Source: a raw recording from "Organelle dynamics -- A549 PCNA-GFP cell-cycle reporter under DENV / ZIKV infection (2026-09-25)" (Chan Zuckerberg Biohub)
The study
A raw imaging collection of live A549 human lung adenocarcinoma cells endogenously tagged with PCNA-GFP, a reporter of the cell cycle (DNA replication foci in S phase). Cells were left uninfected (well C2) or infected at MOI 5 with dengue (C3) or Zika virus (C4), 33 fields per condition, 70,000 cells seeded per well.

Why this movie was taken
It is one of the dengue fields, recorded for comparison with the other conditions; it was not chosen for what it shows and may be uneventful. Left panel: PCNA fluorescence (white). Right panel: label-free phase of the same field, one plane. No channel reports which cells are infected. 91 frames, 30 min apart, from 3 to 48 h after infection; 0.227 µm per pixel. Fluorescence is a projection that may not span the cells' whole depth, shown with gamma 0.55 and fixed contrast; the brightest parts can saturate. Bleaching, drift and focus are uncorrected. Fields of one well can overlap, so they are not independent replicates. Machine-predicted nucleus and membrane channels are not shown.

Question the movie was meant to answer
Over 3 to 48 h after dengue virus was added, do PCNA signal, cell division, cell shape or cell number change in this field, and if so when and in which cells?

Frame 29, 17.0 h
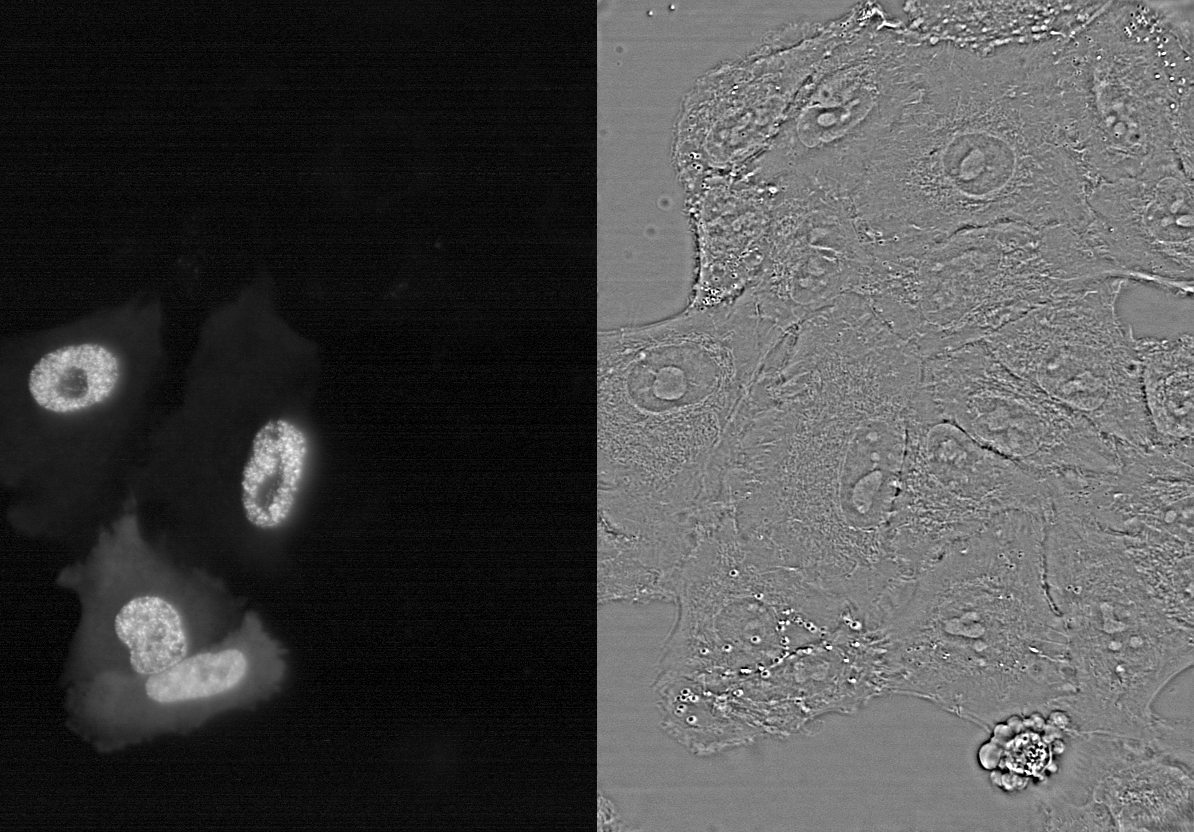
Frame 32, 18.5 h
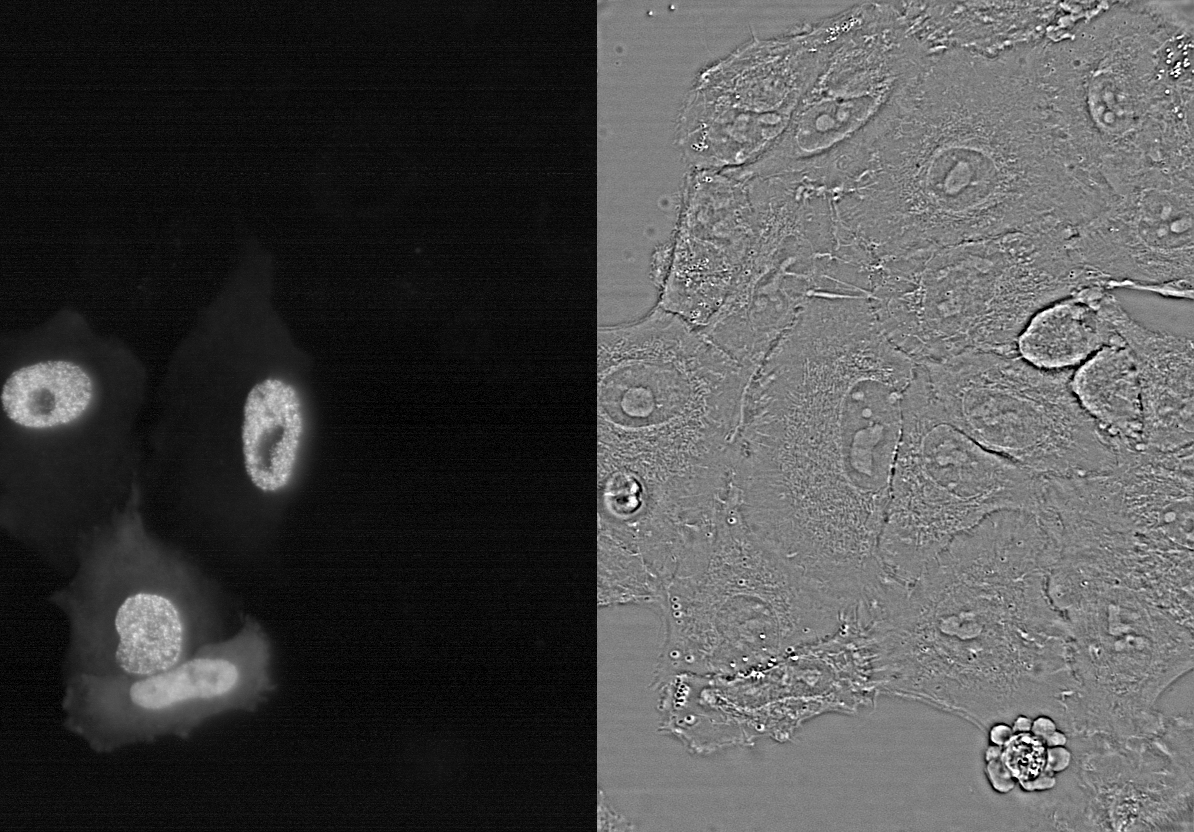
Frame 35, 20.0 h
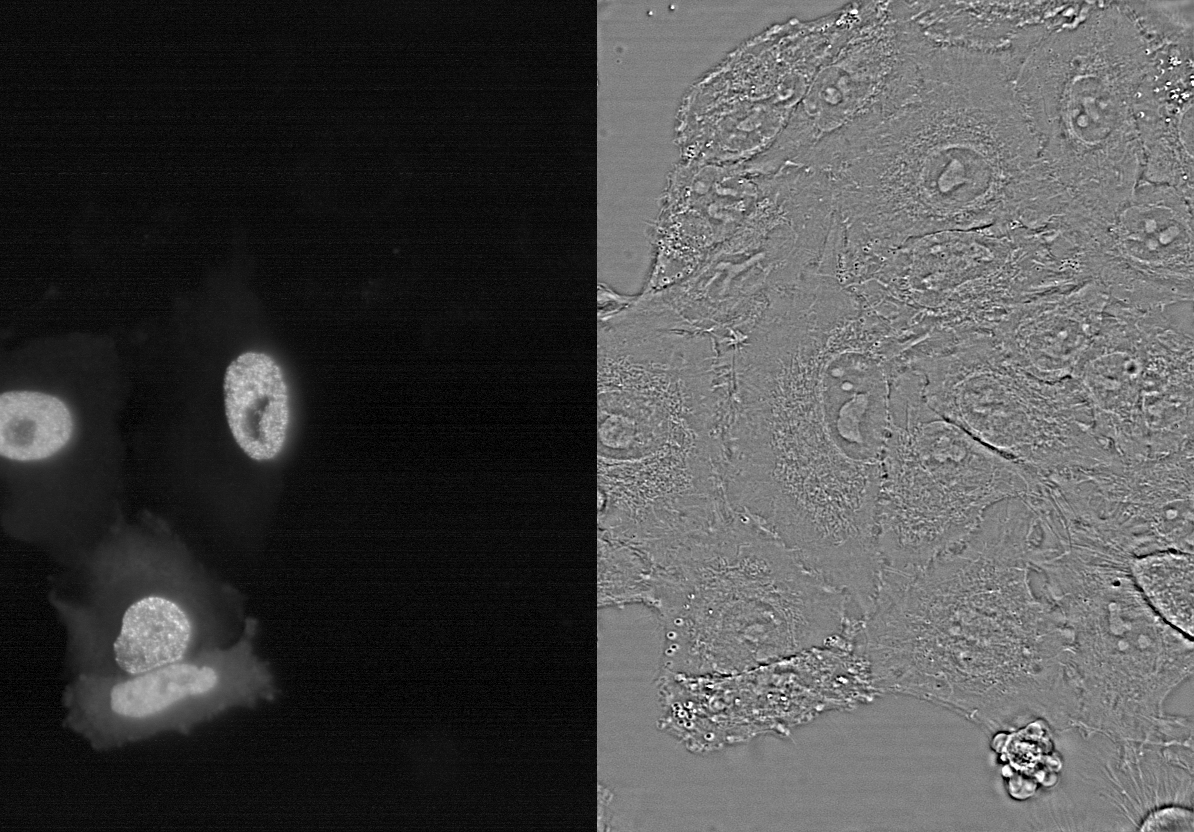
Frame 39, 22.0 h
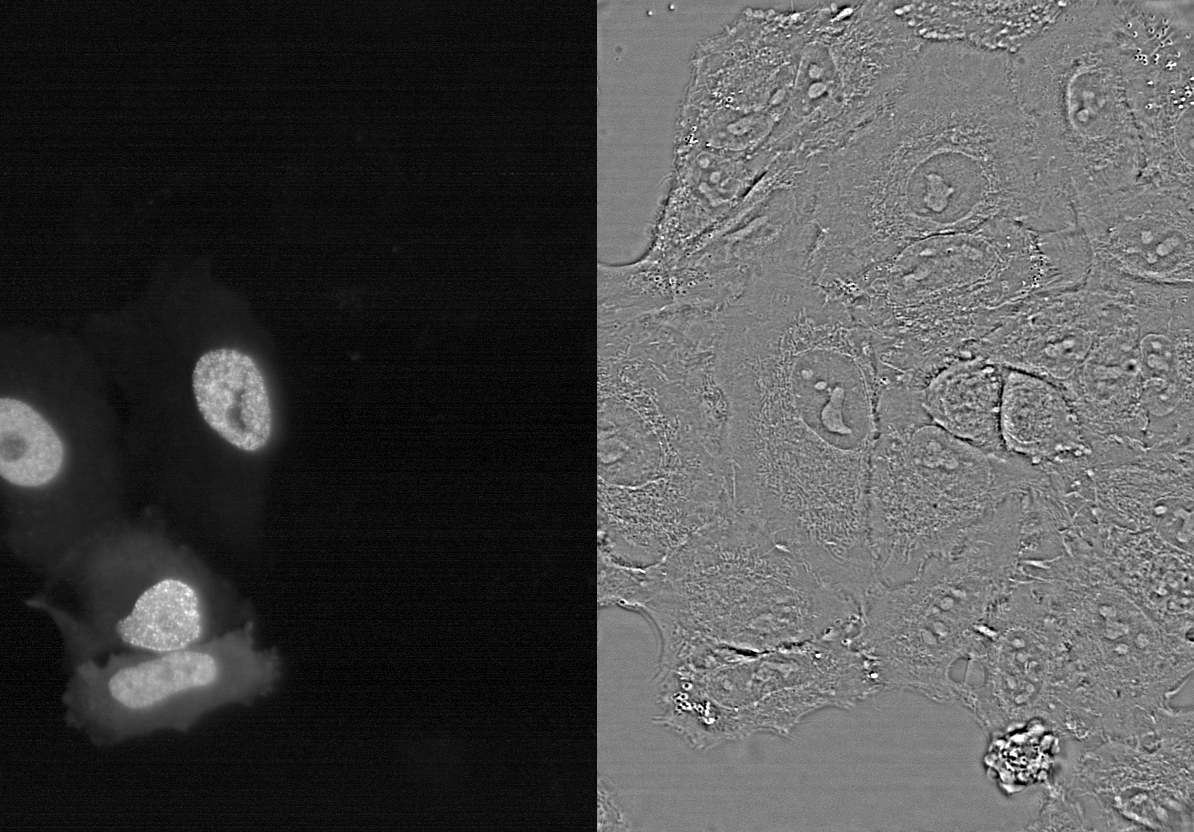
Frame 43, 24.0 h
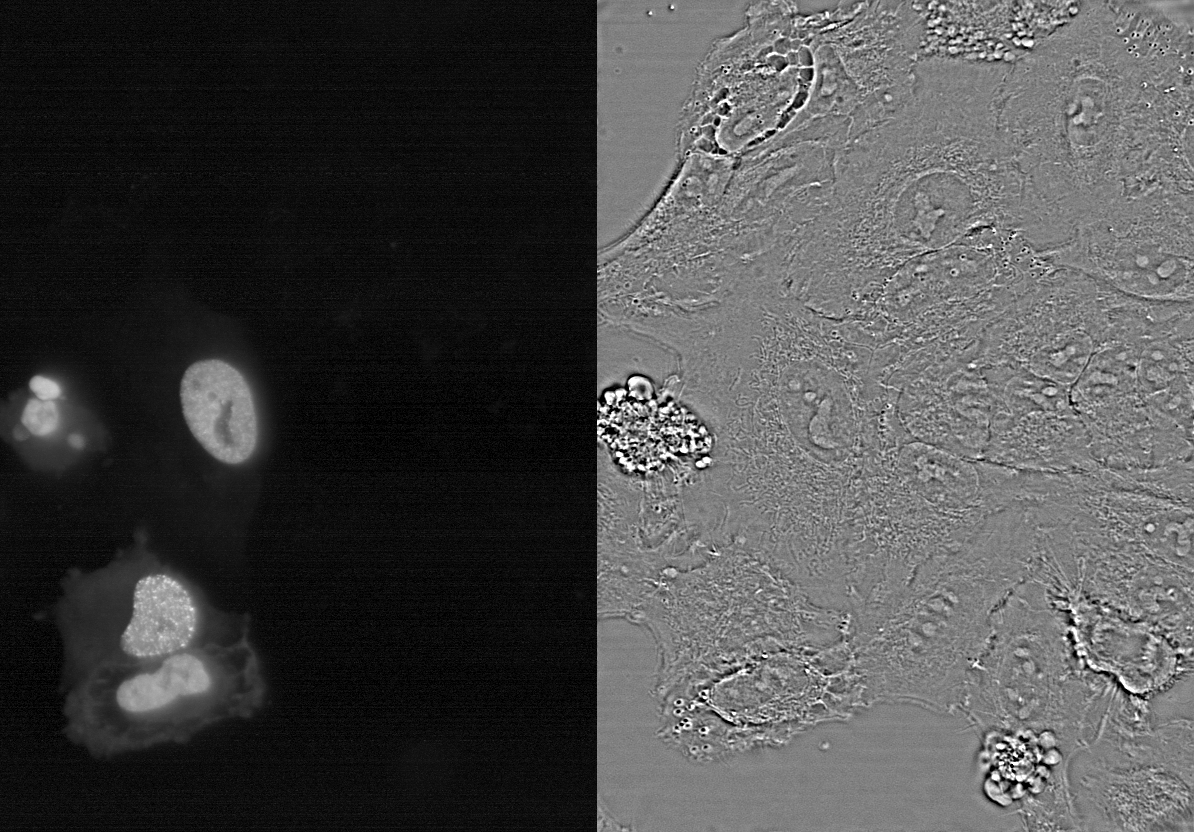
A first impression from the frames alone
A PCNA-excluding domain beside the nucleus persists after the vacuoles clear, next to a notch that began about 11 h before vacuolation. Seen: the nucleus is notched on its outer side from about 17 h, concave by 23.5-25.5 h and kidney-shaped by 28.5 h. From about 30 h a broad, rounded, PCNA-poor region sits against the concave side and remains until 42.5 h, although the phase vacuoles are gone by about 32 h. So the PCNA-poor region is not simply the visible vacuoles. Established: flaviviruses build ER-derived membrane compartments beside the nucleus, and kidney-shaped nuclei around such compartments are reported for Zika virus. Inference: the cell may be accumulating a dense membrane or cytoskeletal compartment that excludes cytosolic protein and presses on the nucleus. A thin cytoplasmic region, a large flat vacuole or an enlarged Golgi/centrosome zone could look the same. If real, nuclear notching plus PCNA exclusion might be a label-free clue to infection.

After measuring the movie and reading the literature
A protein-poor zone beside a dented nucleus
In a lung cell from a dengue-treated well, a zone beside a dented nucleus held somewhat less of a freely spread protein than the cell's rim for about 12 hours, outlasting the bubbles that had filled it; a second dengue-well cell did much the same, but an uninfected cell had a fainter version.

First, the limits. No channel reports infection, ER or thickness, and two automatic comparisons did not separate dengue from uninfected cells. The strong form rests on two cells in one well.

In the upper cell of the lower labelled pair the nucleus has a dent from about 15.5 h. It drifts from the lower left to the left flank, and reaches 2.3 um at 26-26.5 h. Phase texture on that side doubles at 28 h, peaks at 29 h as vacuoles fill it, and falls back by about 33 h, though not quite to baseline. A zone on the concave side stays poorer in PCNA than the cell's rim, by 28-35% at 30-32 h and 16-20% at 38-42 h. The reported observation is thus present. But the zone is PCNA-poor rather than PCNA-free, and in this cell its rim appears only at 30 h. At 23-29 h that side is dim without a rim.

A cell in a second dengue field, C3_0336, shows a similar zone. It is 30-44% below its rim at 25.5-30.5 h, while phase texture is still low. Texture rises at 31.5 h and peaks at 32.5-33 h in the same zone. A weaker dip, 14-29%, remains at 34.5-38.5 h. In that cell the zone cannot be merely what the vacuoles left behind.

A check of the controls weakened the claim. An uninfected cell in C2_0221, with a convex nucleus and no vacuoles, has a fainter zone of 8-19% at 31.5-40.5 h. The late values in the main cell fall in this range. Only the deeper dips, 25-51%, with vacuoles inside, stand apart, in two cells. The other dengue field and the Zika field gave no clear case.

The likeliest explanation, inferred, is that a normal organelle-rich region beside the nucleus enlarges in stressed cells and hosts vacuolation. It may be a viral compartment: in A549 cells West Nile and Zika replication vesicles cluster on one side of the nucleus within vimentin and microtubule cages (PMC13288479), and dengue raises perinuclear ER signal in live cells (PMC9640912). What remains new is the live order of zone and vacuoles, not the compartment.

The projection could have produced part of it. A retracting, thickened edge around thinner cytoplasm would give the same dip, and phase is a single plane, so out-of-plane vacuoles may be missed. Gamma was undone before measuring; drift and bleaching do not affect a ratio within one cell and frame. The archive's stacks could test thickness; dsRNA, ER and vimentin staining could test identity. Pressure on the nucleus is untested.

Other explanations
1) Cell geometry in a projection: a retracting, thickened edge around thinner cytoplasm, about 25%. For: both cells retract; dips are moderate; the projection may not span the cell's depth. Against: the zone adjoins the nucleus, where spread cells are usually thickest. 
2) Remnants of vacuoles, below phase resolution or out of its single plane, about 15%. For: in the main cell the rim appears with the vacuoles, and phase texture stays above baseline afterwards (30-39 against 19-24). Against: in C3_0336 the zone precedes the phase change by about 6 h. 
3) An ordinary Golgi/centrosome region, unchanged, about 10%. For: the uninfected C2_0221 cell has a fainter zone (0.08-0.19) for at least 9 h and has a convex nucleus. Against: the dengue-well dips reach 0.35 and 0.51 and host vacuoles. 
4) Dent from contact with the lower nucleus: may account for the earliest phase only, as the dent faces left and survives separation. Also, the nucleus is in S phase (PCNA foci) and changing shape while it rotates.

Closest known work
Nearest, PMC13288479 (opened): WNV and Zika replication vesicles cluster on one side of the nucleus in A549 cells by 24 h, aggresome-like, in vimentin and microtubule cages. Same cell line and site; differs in virus and fixed staining. Left as new: only the live order of zone, dent and reversible vacuoles seen through a soluble protein, in one to two cells. 
PMC10754076 (opened): flavivirus ER clusters merge live into perinuclear main compartments; no soluble reporter or nuclear shape in passages read. 
PMC7708840 (opened): Zika crescent of dense perinuclear ER; different virus and cells. 
PMC9640912 (opened): live dengue cells show rising perinuclear ER signal; no exclusion. 
PMC13517270 (opened): Zika toroidal ER compartment beside the nucleus; NS3 suffices for a similar structure. 
PMC3447744 (abstract only): kidney-shaped nucleus around a juxtanuclear compartment, in cytomegalovirus. 
PMC9555206 (abstract only): Zika vacuoles as a signature of paraptosis. 
The Zika kidney-shaped-nucleus statement (Cortese 2017, cited in PMC13288479) was not found in text I could read.

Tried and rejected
1) Ray-dip score on all labelled nuclei: nucleus-frames with at least 30 degrees of dip: dengue 0.39, 0.32, 0.34; Zika 0.33; uninfected 0.26, 0.16. Neighbouring, dividing and dim cells give false hits; not evidence of a difference. 
2) Narrower sector score, best dip at least 0.25: dengue 28/48, 8/30, 35/79; Zika 5/17; uninfected 15/38, 9/44. The ranges overlap (dengue C3_0015 27%, uninfected C2_0221 39%), so this test came out against a simple difference. The highest control hits shown were mostly neighbours, edges or dividing cells. 
3) Enclosed-basin score: finds the main zone; 0 frames in C2_0221 and 2 in C2_0007, which on inspection are dark nucleoli and the surrounding cytoplasm with no zone. It misses the open-edged C3_0336 zone and counts gaps there. 
4) Earlier statement that controls showed no comparable zone: withdrawn; a fainter one was measured in C2_0221. 
5) Right-side profiles in the main cell: unreliable from neighbouring glare; up to 0.40 at 24 h.

